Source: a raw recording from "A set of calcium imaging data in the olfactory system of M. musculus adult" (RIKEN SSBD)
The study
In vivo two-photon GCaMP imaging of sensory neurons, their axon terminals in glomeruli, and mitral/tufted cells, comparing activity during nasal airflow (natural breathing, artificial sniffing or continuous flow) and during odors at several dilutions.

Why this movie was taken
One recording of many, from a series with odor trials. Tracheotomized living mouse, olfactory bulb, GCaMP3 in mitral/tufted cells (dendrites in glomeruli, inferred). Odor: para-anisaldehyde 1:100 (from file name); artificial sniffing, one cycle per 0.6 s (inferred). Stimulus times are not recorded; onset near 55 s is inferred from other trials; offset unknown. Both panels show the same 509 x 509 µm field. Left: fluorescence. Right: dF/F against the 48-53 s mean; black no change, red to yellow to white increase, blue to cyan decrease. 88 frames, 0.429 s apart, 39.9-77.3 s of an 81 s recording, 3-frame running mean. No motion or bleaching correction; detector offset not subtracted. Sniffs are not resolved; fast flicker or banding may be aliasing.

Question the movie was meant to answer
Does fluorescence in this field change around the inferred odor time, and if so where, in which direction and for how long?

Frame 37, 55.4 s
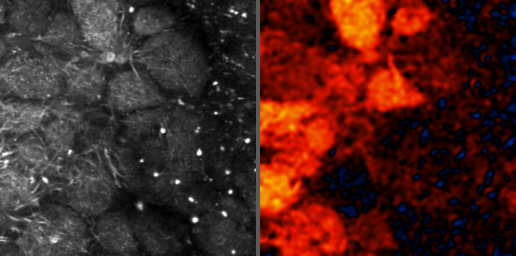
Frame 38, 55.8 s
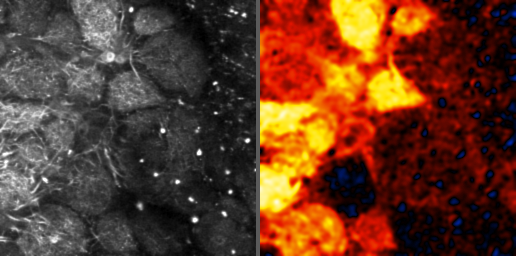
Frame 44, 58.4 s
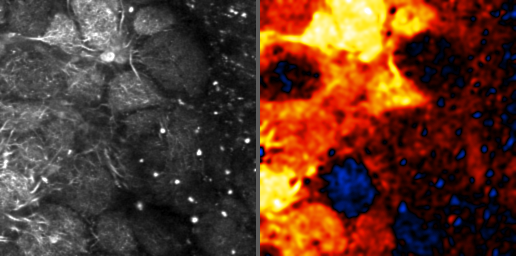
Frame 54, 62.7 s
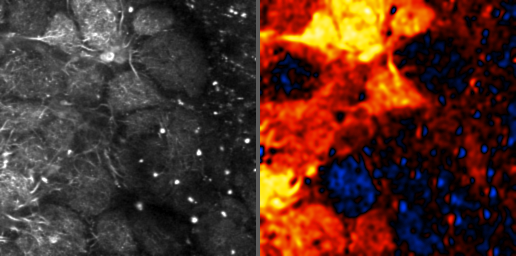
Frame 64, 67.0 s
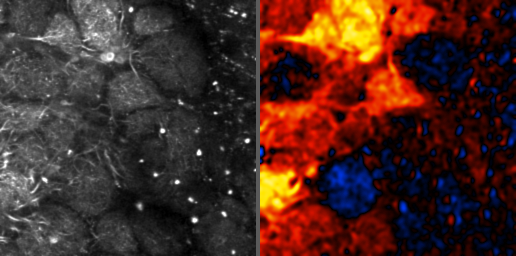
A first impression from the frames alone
One glomerulus fires twice: an odor-period response, a return to near baseline, then a plateau of more than 8 s that outlasts the movie. Seen: tuft calcium rises at 55.4 s, weakens, is near reference at 68.3 s, restarts from 68.7 s and stays strong and sharply bounded at 77.3 s. The notes say two other trials of this odor repeat it. Inference: slow GCaMP3 decay cannot produce a new rise followed by a plateau, so the tufts need renewed drive. Candidates are disinhibition, recurrent excitation or late receptor input. A further option is high-affinity receptor neurons blocked or presynaptically inhibited at 1:100, which recover as lingering odor dilutes. The near-baseline gap is awkward for simple lingering odor.

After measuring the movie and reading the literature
Odor glomerulus switches on again after odor
In three of three trials, one odor-processing unit in a mouse's smell centre responded at odor onset, faded nearly to rest when its neighbours switched off, then switched on again for more than eight seconds with a ripple matching the presumed sniffing rhythm, for reasons these movies cannot settle.

What cannot be tested comes first: there is no valve or airflow record, no receptor-axon imaging and no blank, dilution or duration series, so the cause is open, and the claim covers one glomerulus in one field.

In 3 of 3 trials this glomerulus in the mouse olfactory bulb, imaged in what are inferred to be mitral/tufted dendrites, responds twice. It peaks just after odor onset, falls to about a third, dips when strongly responding neighbours switch off, and climbs again within one to two seconds. It is still raised by 66-89% when the excerpts end. Among 10 regions it alone re-rises strongly; two others do so weakly. The dip stays slightly above baseline.

This is not an imaging fault. Registration hardly changes the trace, and the steadier trials show equal or larger plateaus. Blurred light from a neighbour contributes to the first response, but the glomerulus's own fine processes brighten both times, dim in between, and show nearly the same pattern (correlation 0.85-0.87). Running averages smear timing and shrink fast signals but cannot produce a second rise.

The first reader was right that slow indicator decay fails and renewed drive is needed. The pixels add a clue: sniffs at 1.67 Hz should alias to 0.66 Hz, and the plateau carries a 0.64-0.66 Hz ripple, glomerulus-shaped and nearly absent just below. That makes drive or pacing by inhalation likely and purely tonic activity unlikely. The ripple is four to eight times its pre-odor size, but relative to the calcium response it is no larger than during odor, so coupling is not stronger after odor. The sniff period is inferred and the window short.

Two sources remain about equally likely. Recovering or very sensitive receptor neurons meeting thinning odor would give the same ripple depth as odor does, but would not obviously dip first, and stronger decline did not predict stronger rebound across the field. Release from odor-driven inhibition fits a second glomerulus whose airflow ripple shrinks in odor and overshoots afterwards, but that overshoot is much smaller.

The nearest paper opened, PMC8474650, found on and off responses together in 28 of 500 output measurements, not in receptor input. PMC13066794 describes persistent post-odor glomerular activity. What is left as new is modest: the dip, the long delayed plateau and its ripple in one glomerulus. The source paper could not be read and may plot this trace.

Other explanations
1. Tonic self-sustained recurrent or intrinsic plateau: about 10%. For: nearly flat 7 s. Against: sniff-frequency ripple. Recurrent activity paced by airflow is not excluded.
2. Slow GCaMP3 decay: below 1%. Against: 0.13 to 0.86 rise after the dip.
3. Drift or focus: below 2%. For: up to 0.95 px drift in the main movie. Against: trials 8 and 7 drift 0.4 px or less with equal or larger plateaus. Axial motion was not measured directly.
4. On-response only neighbour light: about 3%. For: shared time course with the strip below; over half the peak goes on full subtraction. Against: fine-structure projection and pattern correlation 0.85-0.87.
5. Second odor puff or valve event: about 5%. For: no log. Against: strong responders stay near baseline during the plateau.
6. Projection, averaging or excerpting: the 3-frame mean smears times by about 0.4 s and cuts the ripple to 19% of its raw size, but cannot create a second rise. Undersampling does turn sniffing into the 0.66 Hz ripple; a non-sniff source at 0.66 Hz cannot be formally excluded, though it is glomerulus-shaped. The excerpt ends at 77.3 s, so duration is only a lower bound. Single plane; no projection known. The gray panel is clipped and gamma-coded (inverted here), so dF/F values are approximate.

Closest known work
Nearest, PMC8474650 (opened at passages): two-photon M/T glomerular output in mouse; 28 of 500 measurements had both on and off responses, not seen in receptor input. Same: on plus off in one glomerulus. Left as new: the dip, delayed plateau lasting more than 8 s, and sniff-frequency ripple, in one glomerulus.
PMC13066794 (opened at passages): long-lasting OFF responses in mouse M/T glomeruli, largely separate from and anticorrelated with ON. Same: persistence. Differs: here the same glomerulus was ON.
PMC3578271 (opened at passages): transient OFF responses in juxtaglomerular cells and 2% of 91 responding glomerular regions; latency follows odor duration.
PMC4219419 (opened at passages): occasional mitral off-responses, none in almost 1,000 external tufted cell-odor pairs.
PMC8059884 (opened at passages): glutamate signals, some returning slowly to baseline after offset.
PMC9925048 (opened at passages): locust receptor neurons with an offset motif, inhibited during odor.
PMC5890244 and PMC11908152: opened, nothing relevant in the searched passages.
PMC3761593 (odor afterimage, PNAS 2013; title from a reference list): not readable.

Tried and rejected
Graded receptor-block prediction (more decline during odor, more rebound): opposite sign, Spearman of sustained/peak versus late +0.12, +0.23, +0.42, partly driven by the upper tuft.
Earlier idea that the plateau couples more strongly to inhalation than the odor response: withdrawn, because ripple per dF/F is unchanged.
Ripple phase: reproducible (late minus odor -49, -59, -56 degrees) but sensitive to alias-frequency error, so not used to choose a source.
Pure off glomerulus lit by a neighbour: rejected by fine structure.

